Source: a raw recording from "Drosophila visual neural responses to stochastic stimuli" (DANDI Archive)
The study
The authors image neurons of the motion-detection circuit in the optic lobe of living fruit flies viewing visual stimuli. They alter ion channel expression in single cell types to ask how the timing of excitatory and inhibitory inputs affects the speed tuning of the direction-selective cells T4 (light edges) and T5 (dark edges). Mi4 is one inhibitory input to T4.

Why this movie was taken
It is one of many recordings, not chosen for its content. By its label (T4T5_GC6f_Mi4) it is a genetic control: Mi4 driver, no manipulation; female. T4 and T5 express GCaMP6f (brighter when calcium rises; 930 nm excitation). Left: fluorescence, fixed contrast. Right: dF/F against each pixel's 25th percentile in this clip, -34.8% (black) to +402.9% (white), dim pixels damped. It covers 0 to 59.69 s in 195 frames, each averaging 4 raw frames (about 0.31 s), the first 780 of 12762; times assume 13 Hz. Averaging hides faster changes. Frames appear already motion-corrected, so black margins and jumps can occur; bleaching is uncorrected. Stripes or uniform flicker are probably stray stimulus light. Stimulus content and times, and scale, are not recorded; orientation may be rotated or mirrored.

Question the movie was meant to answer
When and where, if at all, does calcium in T4 and T5 change during a session with visual stimuli in this control fly?

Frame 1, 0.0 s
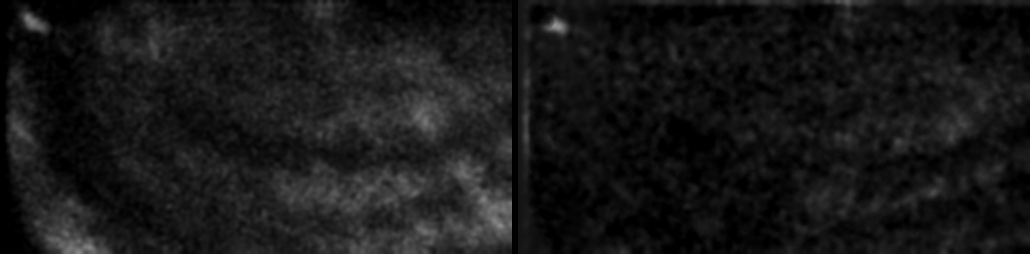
T4 and T5 are the fly's first strongly direction-selective neurons. From other work, T4 dendrites in medulla layer 10 read light edges and T5 dendrites in the first lobula layer read dark edges. Both send axons to the lobula plate, where four layers each receive the subtypes tuned to one of four directions. T4 compares inputs from neighbouring points in visual space: Mi1 and Tm3 provide fast excitation, while GABAergic Mi4 supplies slower, offset inhibition whose timing should help set the preferred speed. Here Mi4 is unmanipulated and carries no reporter, so this fly shows how T4 and T5 behave with normal inhibition.

The T4/T5 processes form broad, curved bands separated by darker gaps, probably lobula plate layers or neighbouring neuropils; the frame alone cannot assign them, or separate T4 from T5. Calcium is near its low baseline almost everywhere, as expected of cells that fire little calcium signal without preferred motion. Two bands flanking a dark gap sit faintly above baseline, which could be weak activity, early unbleached fluorescence or noise. The small bright spot at the tissue's corner is isolated and could reflect edge motion, so I would not call it a response.

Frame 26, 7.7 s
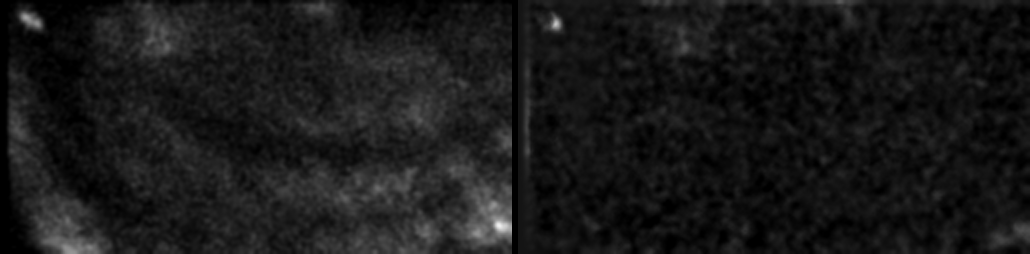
A small group of T4/T5 processes near the upper margin of the tissue fires a brief calcium transient. GCaMP6f is faintly raised there at 5.2 s, clearly bright at 6.5 s and almost back to baseline by 7.7 s, while most of the tissue stays quiet. A weaker patch beside it and another deeper in the tissue, across the dark gap, brighten at the same time. T4/T5 terminals are arranged retinotopically, so a compact, short signal would fit a local motion cue crossing a few columns' receptive fields. The deeper patch could be the same columns in another layer or neuropil, but that is a guess, and spontaneous activity is possible without stimulus times. The fall within about 1.2 s fits input ending and calcium being cleared, followed by GCaMP6f's sub-second decay.

Earlier, at 1.2 s, bands on the opposite side brighten patchily and fade by 2.5 s; the tissue margin changes too, so movement may contribute. The corner spot splits and shifts, supporting edge motion.

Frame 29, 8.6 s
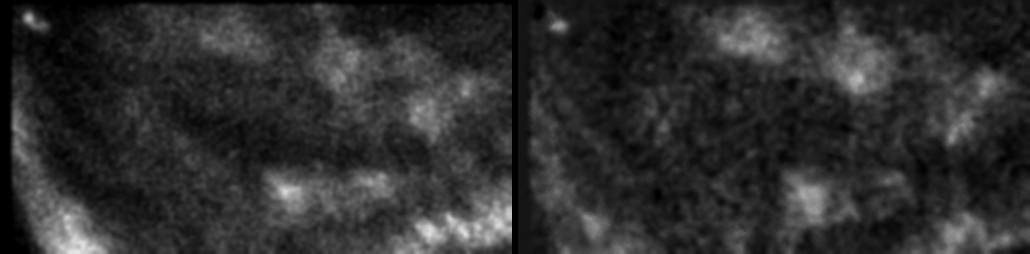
Several separate groups of T4/T5 processes now raise calcium together, a wider recruitment than the single small group at 6.5 s. At 8.0 s the bands on both sides of the dark gap are only slightly brighter. By 8.3 s GCaMP6f rises in compact patches on both sides and along the tissue's lower margin. By 8.6 s these are stronger, and another patch at the upper margin, barely raised one frame before, has joined. The outer band responds first: its signal climbs abruptly at 8.0 s and has roughly doubled by 8.6 s, far more than a small focus change would give, so its processes were probably driven too.

The staggered onset fits local motion reaching different columns' receptive fields at different times, or cells with different direction tuning responding in turn; without stimulus times, neither can be confirmed. Intact Mi4 inhibition may help keep T4 responses selective, but this recording cannot test that. Signal is still climbing, so input is probably ongoing.

Even the unlabelled margin and the dark gap begin to lift, so part of the diffuse rise is probably stray stimulus light or out-of-focus fluorescence. That would fit a change on the screen, and it cannot make strong patches beside quiet neighbours.

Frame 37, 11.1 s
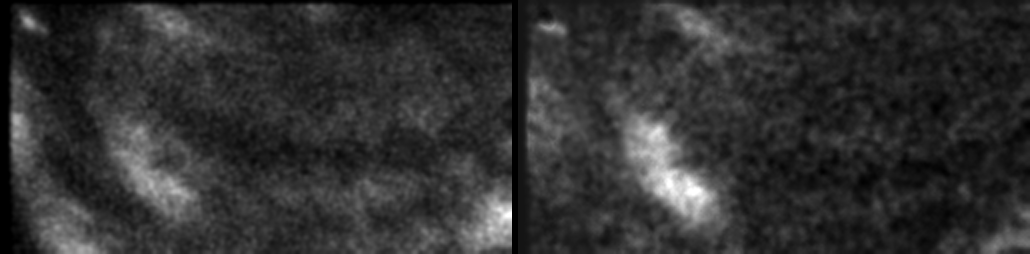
T4/T5 activity passes from the earlier scattered groups to a different set of processes. The upper-margin patches fade from 8.9 to 9.8 s. In the band across the dark gap, one patch dims while its neighbour stays bright until 9.8 s, and both are weak by 10.2 s. A curved stretch of band on the opposite side of the tissue then lights up, patchily at 10.8 s and strongly by 11.1 s, when its brightest part lies further along the band. A smaller group at the upper margin joins it.

If the band is retinotopic, this rapid, continuous recruitment would fit an edge sweeping across neighbouring columns, and the silence elsewhere would fit other columns or direction subtypes losing their drive. That is a guess without stimulus times. The outer band also changes shape at 11.1 s, so the focal plane may have shifted, but that is unlikely to explain such a strong, confined rise in GCaMP6f.

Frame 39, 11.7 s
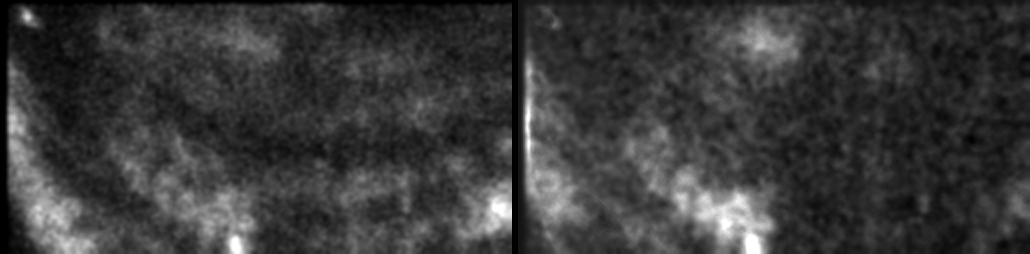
T4/T5 activity travels along the curved band as a moving front, recruiting new processes ahead while those behind fall quiet. The stretch that was bright at 11.1 s has dimmed at its upper end by 11.4 s, when the strongest GCaMP6f signal lies further down the band. By 11.7 s the signal has reached the lower margin and the middle stretch is fading too. The upper-margin group shifts in roughly the same direction over the same frames.

These parallel shifts strengthen the earlier guess of an edge sweeping across retinotopic columns, perhaps read by two layers or neuropils at once, though stimulus times are still missing. The corner spot barely moves in the fluorescence, so tissue drift alone cannot explain such shifts. The trailing decay probably combines loss of local drive with calcium clearance.

The compact, very bright spot at the lower margin appears within one frame; it could be a strongly active process or one moving into view. The outer band also brightens, but a thin line at its edge indicates some movement there.

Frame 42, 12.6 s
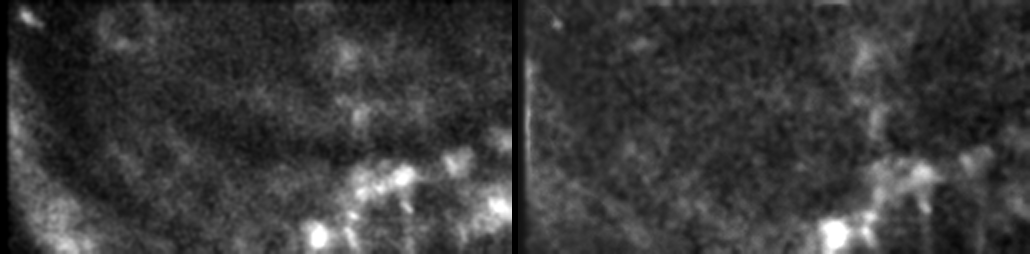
The front of T4/T5 activity continues past the lower margin and recruits the next stretch of band, while the stretch active at 11.7 s returns almost to baseline. GCaMP6f weakens at 12.0 s, lies a little further along at 12.3 s, then rises sharply by 12.6 s in a curved chain of patches. The group across the dark gap moves the same way, fading at 12.0 s and reappearing further along as two patches by 12.6 s. The corner spot stays nearly in place, so lateral drift cannot explain these shifts.

This supports an edge crossing retinotopic columns, seen in two layers or neuropils at once. The dip may reflect uneven drive between columns, though softer detail at 12.0 s suggests that focus contributes. A new compact spot at the front makes the earlier one more likely an active process too. Thin processes running from the chain are probably neurites of responding cells, perhaps axons, but they may also simply be sharper in this plane.

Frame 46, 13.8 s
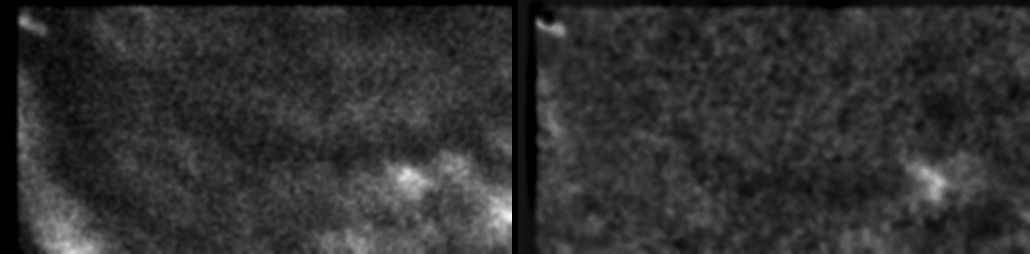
T4/T5 activity dies down over this second behind the front, but not where the front ended. The group across the dark gap peaks last, with two patches of GCaMP6f strongest at 12.9 s, about half as strong at 13.2 s and near baseline by 13.5 s. The lower-margin processes fade more gradually and hold only about a quarter of their 12.6 s signal by 13.8 s. The far end of the curved chain behaves differently: its main patch keeps most of its signal through 13.8 s, and a weaker stretch just beyond it stays raised too.

This would fit an edge leaving most of these columns' receptive fields, with calcium clearing behind it. The lingering stretch may still be driven or may be clearing slowly. The front no longer advances clearly.

The tissue shifts and changes focus around 13.2 s, when ring-like outlines sharpen, possibly cell bodies with dim nuclei. The very bright spot of 12.6 s vanishes within one frame, so I now think movement contributed more to it than I suggested.

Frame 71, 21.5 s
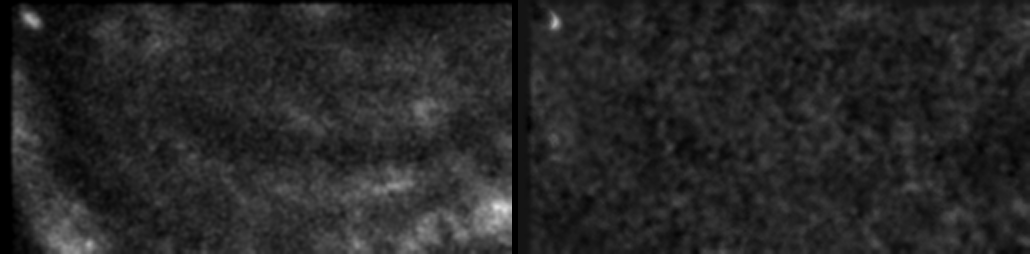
T4/T5 processes where the front ended stay active for almost four seconds before the whole field falls quiet. GCaMP6f remains raised in the lingering patch, in its neighbours along the band and in a weaker parallel row at the lower margin until about 16.6 s. A faint group also appears across the dark gap from about 15.7 s. The band is largely dim by 17.2 s, the lower-margin groups fade by about 19 s, and local signals are then near their minimum to 21.5 s.

This plateau is far longer than GCaMP6f decay after a brief input, so some drive probably continued where the front stopped. A static or very slow feature left over those columns would fit, as would prolonged firing or slow calcium clearance; the frames cannot separate these. The two rows could be two layers reading the same columns.

The row looks sharpest at 15.1 s because detail sharpens about every third frame, so that is not a new response. The quiet that follows fits a static scene or ineffective motion, not necessarily darkness: the whole field, even the dark gap and unlabelled margin, stays brighter than before 8 s, probably from stray light or out-of-focus fluorescence. Bands still visible in raw fluorescence are mostly resting GCaMP6f.

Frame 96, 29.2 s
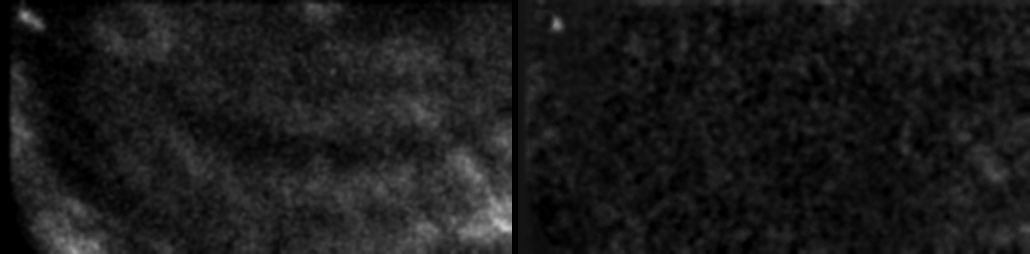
T4/T5 processes leave their quiet state, and a second front of activity runs along the curved band in the same direction as the one at 10.8 to 12.6 s. First, at 22.2 s, GCaMP6f rises in patches on both sides of the dark gap and at the lower margin. At 23.1 to 23.4 s the upper curved band and a very bright spot at the upper margin light up. The signal moves down the band by 23.7 s, reaches the lower margin at 24.0 to 24.3 s and recruits the lower band's further processes and groups across the gap by 24.9 to 25.2 s. A weaker strip deep across the gap advances the same way from 23.4 s. Signals shrink from 25.8 s, and the field is near baseline by 28.0 to 29.2 s.

The same strips recruited in the same order about 12 s later fits another edge crossing the same retinotopic columns in the same direction. The unlabelled margin brightened from about 8 to 12 s and dims from about 22 to 27 s, so the first edge could have been light and driven T4, and this one dark and driven T5. That is a guess, because both cells carry GCaMP6f.

The return of activity means that the lull was a lack of effective input, not lost responsiveness. The faint streak left at 29.2 s is probably a resting neurite in focus.

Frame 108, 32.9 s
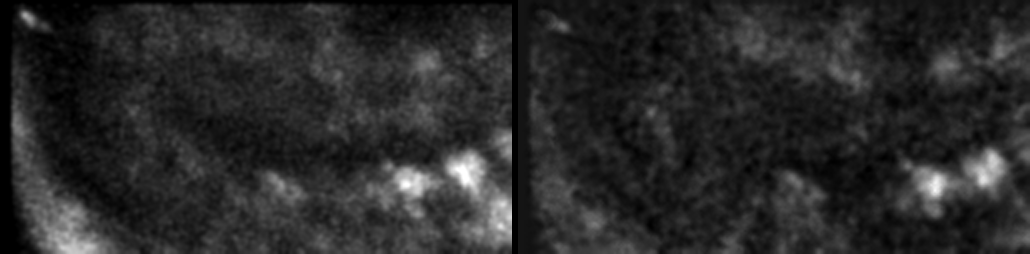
T4/T5 processes stay quiet for about two more seconds, then respond abruptly. GCaMP6f remains near baseline through 31.7 s. At 32.3 s it rises faintly in a patch of the band nearer the lower margin, and the outer band jumps, nearly doubling by 32.6 s as it did at 8.0 to 8.6 s. Two clusters further along the lower band then fire in order: the one at the far end is already strong at 32.6 s, when its neighbour is barely raised, and by 32.9 s both are bright. Weaker patches join across the dark gap and toward the upper margin.

The repeat of the outer band's jump together with the same lower-band patch suggests a similar stimulus onset, and it is too large for the focus change I would otherwise suspect. The two clusters' staggered onset fits motion reaching the far end's columns first, although two sites do not make a front. Spontaneous activity is less likely given the repeat, but cannot be excluded.

One cluster arises where the faint streak lay, so that streak probably belonged to processes that can respond. The ring-like outline seen at 30.5 s coincides with a sharper frame and little other change, so focus probably explains it.

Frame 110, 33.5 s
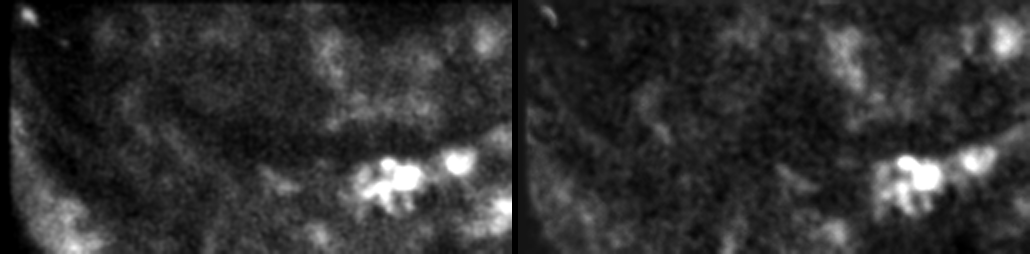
T4/T5 activity moves along the lower band from the far-end cluster to its neighbour, away from the far end. The far-end cluster is strongest at 32.9 s and declines at 33.2 and 33.5 s, while the neighbouring cluster's GCaMP6f signal more than doubles over the same time and becomes very bright, spreading further in that direction and into finger-like processes on its lower side. These are probably branches or terminals of neighbouring cells. The continued rise over about 0.6 s suggests sustained drive, with calcium accumulating faster than it is cleared.

This orderly hand-over fits an edge beginning to cross neighbouring retinotopic columns, in the opposite sense to the front of 10.8 to 12.6 s. Detail sharpens at 33.5 s, so focus may explain why the far-end cluster looks more compact and exaggerate part of the other's gain. Across the gap, one elongated patch strengthens while another signal fades and reappears farther toward the tissue's far side. These shifts differ in direction, so several columns or subtypes probably respond together, though stimulus times are missing.

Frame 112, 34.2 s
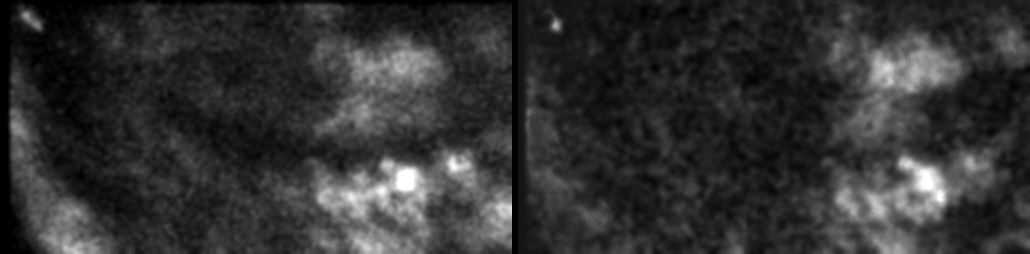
T4/T5 activity widens from a few intense clusters into broader, weaker groups on both sides of the dark gap. The strongest cluster stays bright at 33.8 s and has lost about a fifth of its GCaMP6f signal by 34.2 s, while patches beside it, farther along the band from the far-end cluster, and others nearer the lower margin brighten. The far-end cluster dims throughout. Across the gap, the elongated and far-side patches fade, and processes between them go from one faint spot at 33.8 s to a wide, strong patch by 34.2 s.

This turnover fits drive leaving some retinotopic columns and reaching others, with calcium clearing in the first. Along the lower band, recruitment keeps running away from the far end, as an edge might; across the gap it fills in between fading patches, so a single shared front still fits poorly there. Other direction subtypes taking over in that region is equally possible.

The finger-like processes blur and an edge line appears at 33.8 s, so a small focus shift may exaggerate the cluster's dimming and the spread.

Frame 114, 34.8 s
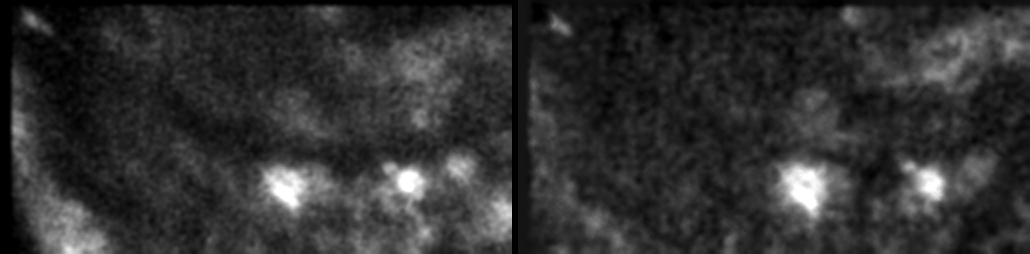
T4/T5 activity reaches a new stretch of the lower band, where a compact group of processes fires one of the strongest signals so far. This stretch is near baseline at 34.2 s, but by 34.5 s several GCaMP6f spots are very bright together, probably neighbouring branches or terminals driven almost at once. By 34.8 s its trailing side has dimmed and its brightest part lies slightly further along. The patches between it and the older cluster also fade, as if drive had moved on, while that cluster keeps a compact core.

Just across the dark gap, a weak patch shifts the same way and ends opposite the new group. I therefore underrated a shared front at 34.2 s: an edge read by two layers or neuropils fits these two strips. It continues the movement away from the far end begun at 32.9 s. The wide patch deeper across the gap behaves differently: it peaks at 34.5 s, then fades while the far side brightens, so activity there shifts the opposite way. Another direction subtype or a second edge may be involved.

Softer focus at 34.8 s probably helps merge the spots.

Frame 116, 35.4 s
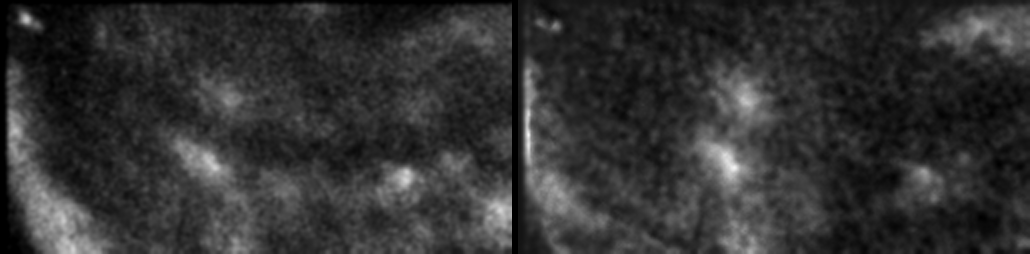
T4/T5 activity moves on again in two strips at once, which strengthens the case for a shared front and shows that it runs opposite to the front of 10.8 to 12.6 s. In the lower band, the group that fired so strongly at 34.8 s drops to half its GCaMP6f signal by 35.1 s, while processes just ahead begin to brighten. By 35.4 s these form a clear, elongated patch toward the curved band, and the older group is weak. Across the dark gap, the weak partner patch fades, and a stronger one appears opposite the new group. The corner spot shifts far less than this, so tissue drift cannot account for the step.

The strips differ as well as the direction. The two patches now hug the dark gap on either side, whereas the earlier front ran along the curved band nearer the lower margin and a strip deeper across the gap. Opposite motion recruiting different strips would fit direction-tuned subtypes in separate layers; from other work, lobula plate layers 1 and 2 carry opposite horizontal directions and layers 3 and 4 opposite vertical ones (PMC5582866).

The loss within 0.3 s is fast for calcium clearance and GCaMP6f decay alone, so softer focus at 35.1 s probably adds to it. The far-side processes stay raised, so they probably follow a different drive.

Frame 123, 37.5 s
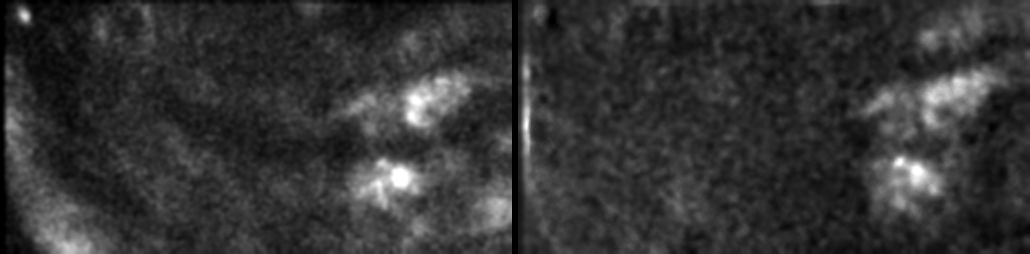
T4/T5 processes finish one front, pause, then start another response where the earlier one was strongest. The paired groups of 35.4 s weaken while patches further ahead light up, and by 36.0 s activity has reached the curved band on the opposite side of the tissue, where the front of 10.8 s began. It is fading by 36.3 s, when the older cluster is also near baseline. At 36.6 s two places on opposite sides of the dark gap rise together: the older cluster and an elongated patch facing it. Both strengthen through 36.9 s and are strong by 37.5 s.

The front therefore crossed most of the visible columns, in the reverse sense to the first one. Paired recruitment across the gap again fits two layers or neuropils reading the same retinotopic columns. The restart, with no stretch in between, fits a new edge entering those receptive fields, or other subtypes being driven; both are guesses without stimulus times.

The quiet hollow in the upper patch may be a gap between processes or a non-responding profile. Detail sharpens at 37.5 s, so a focus change probably exaggerates the final gain, but not the onset.

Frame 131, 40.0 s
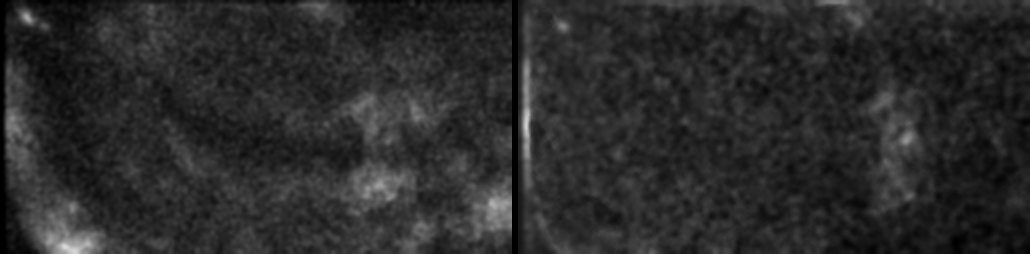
T4/T5 activity on the two sides of the dark gap shrinks to one narrow strip and dies out without moving on to new columns. The patch across the gap loses its far half quickly: GCaMP6f there falls by about a third by 37.8 s and to about a quarter by 38.5 s, while the far-side processes fade with it. Its near half and the lower cluster facing it decline more slowly. From 39.1 s they form a weak strip spanning the gap, with a small elongated process briefly brighter at 39.7 s and only a trace left at 40.0 s.

The uneven decline suggests that drive left the far-half columns first and lingered in the columns under the strip, which the two bands share. It could also reflect different calcium handling in different processes. The lower cluster is slightly brighter at 38.8 s, but that frame is also sharper, so I would not read it as a new response or as the two bands separating.

The strip itself may be neurites linking the two bands, still holding some calcium. A fade over about two seconds is slow for GCaMP6f alone and fits waning input plus clearance.

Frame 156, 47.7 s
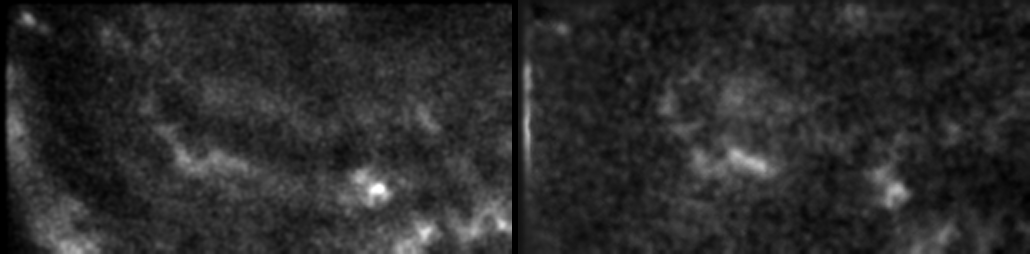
T4/T5 processes fall silent for about four seconds, then a fourth front of activity sweeps along the bands flanking the dark gap toward the curved band. The weak strip across the gap fades by 41.2 s, and local GCaMP6f signals stay near their minimum to 45.2 s, while the whole field keeps a raised background as in the 19.1 to 21.5 s lull. Activity starts at the tissue's far edge and in an elongated process at 45.5 to 45.8 s. By 46.5 s two compact spots in the lower band are among the strongest signals so far, and groups join across the gap, on the far side and at the lower margin. At 46.8 to 47.1 s paired patches glow on both sides of the gap, by 47.4 s the pair lies further along, and by 47.7 s it has reached the start of the curved band.

Two strips hugging the gap advance together in the direction of the 32.9 to 36.0 s front, which fits another edge moving that way across the same columns. The unlabelled margin begins to dim from about 46 s, so this edge may be dark, where the previous one came with brightening; if so, T5 would be the likelier responder, but that is a guess.

A separate pair of spots in the lower band stays lit behind the front, so some processes there have another or more lasting drive. The corner spot shifts much less than the front.

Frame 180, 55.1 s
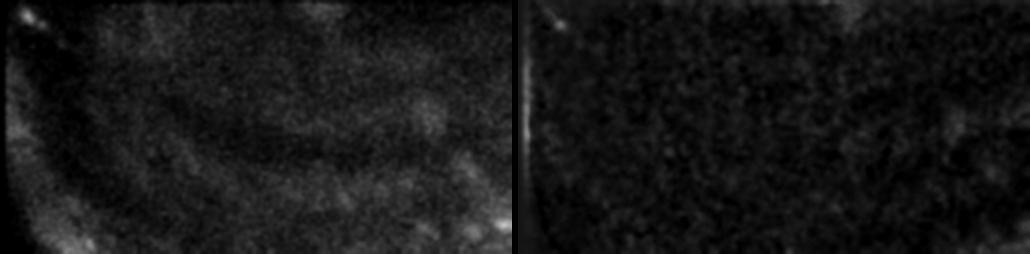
T4/T5 activity completes its sweep at the upper margin, winds down over about three seconds, and then the field goes silent. At 48.0 s two parallel strips of the curved band are strongly active, and by 48.3 s the strongest GCaMP6f lies at their upper end, beside a ring-like outline that is probably a cell body. This end of the front has lost most of its signal by 49.2 s. The bright spots left behind in the lower band hold to about 48.6 s, then fade within a second. Weaker responses follow at 49.5 to 50.5 s at the upper margin, in the elongated process and on both sides of the dark gap. Nearly everything is at baseline from 52.0 to 55.1 s.

The front therefore ends where the 10.8 s front began, as the 36.0 s one did, which fits reversed motion over the same retinotopic columns. The weak second rise is not just calcium clearing, so some columns or subtypes probably still received brief drive.

The bands remain distinct at 52.6 and 53.8 s, so defocus does not explain the silence. Unlike the lull at 42.5 to 45.2 s, the diffuse background has fallen too. The two kinds of quiet would fit a static bright screen and a dark one, a guess without stimulus times.

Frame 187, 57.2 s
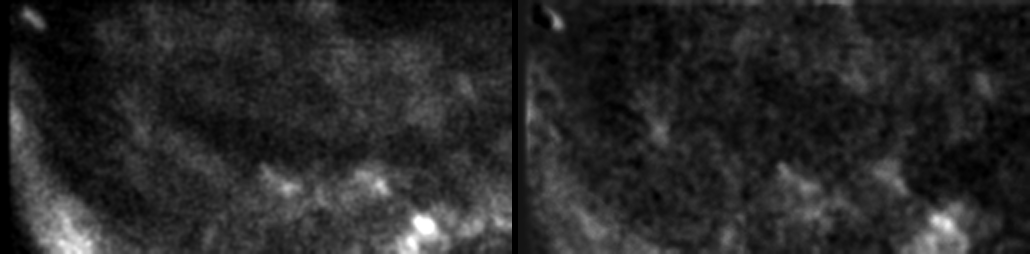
T4/T5 processes stay silent for about another second, then several separate groups in the lower band and at the lower margin begin firing. GCaMP6f remains near baseline through 56.3 s, with only one small patch raised near the lower band at 56.6 s. By 56.9 s two groups in that band and another at the lower margin are active, and by 57.2 s the lower-margin group is by far the strongest. A weak patch on the opposite side of the tissue and faint processes across the dark gap rise too. The outer band again jumps, doubling between 56.3 and 57.2 s.

The lower-band and lower-margin groups and the outer band are the ones that came on at 8.0 to 8.6 s, about 48.6 s earlier. Spontaneous activity would not be expected to bring back the same places together, so a repeated stimulus driving the same columns and subtypes is the better explanation. The groups strengthen roughly in place, so no travelling front is visible. Responding again after the lull supports missing effective input rather than lost responsiveness.

The corner spot shifts at 57.2 s and the dark gap blurs, so movement may add to the final gain, but it does not explain the outer band's abrupt, repeated rise.

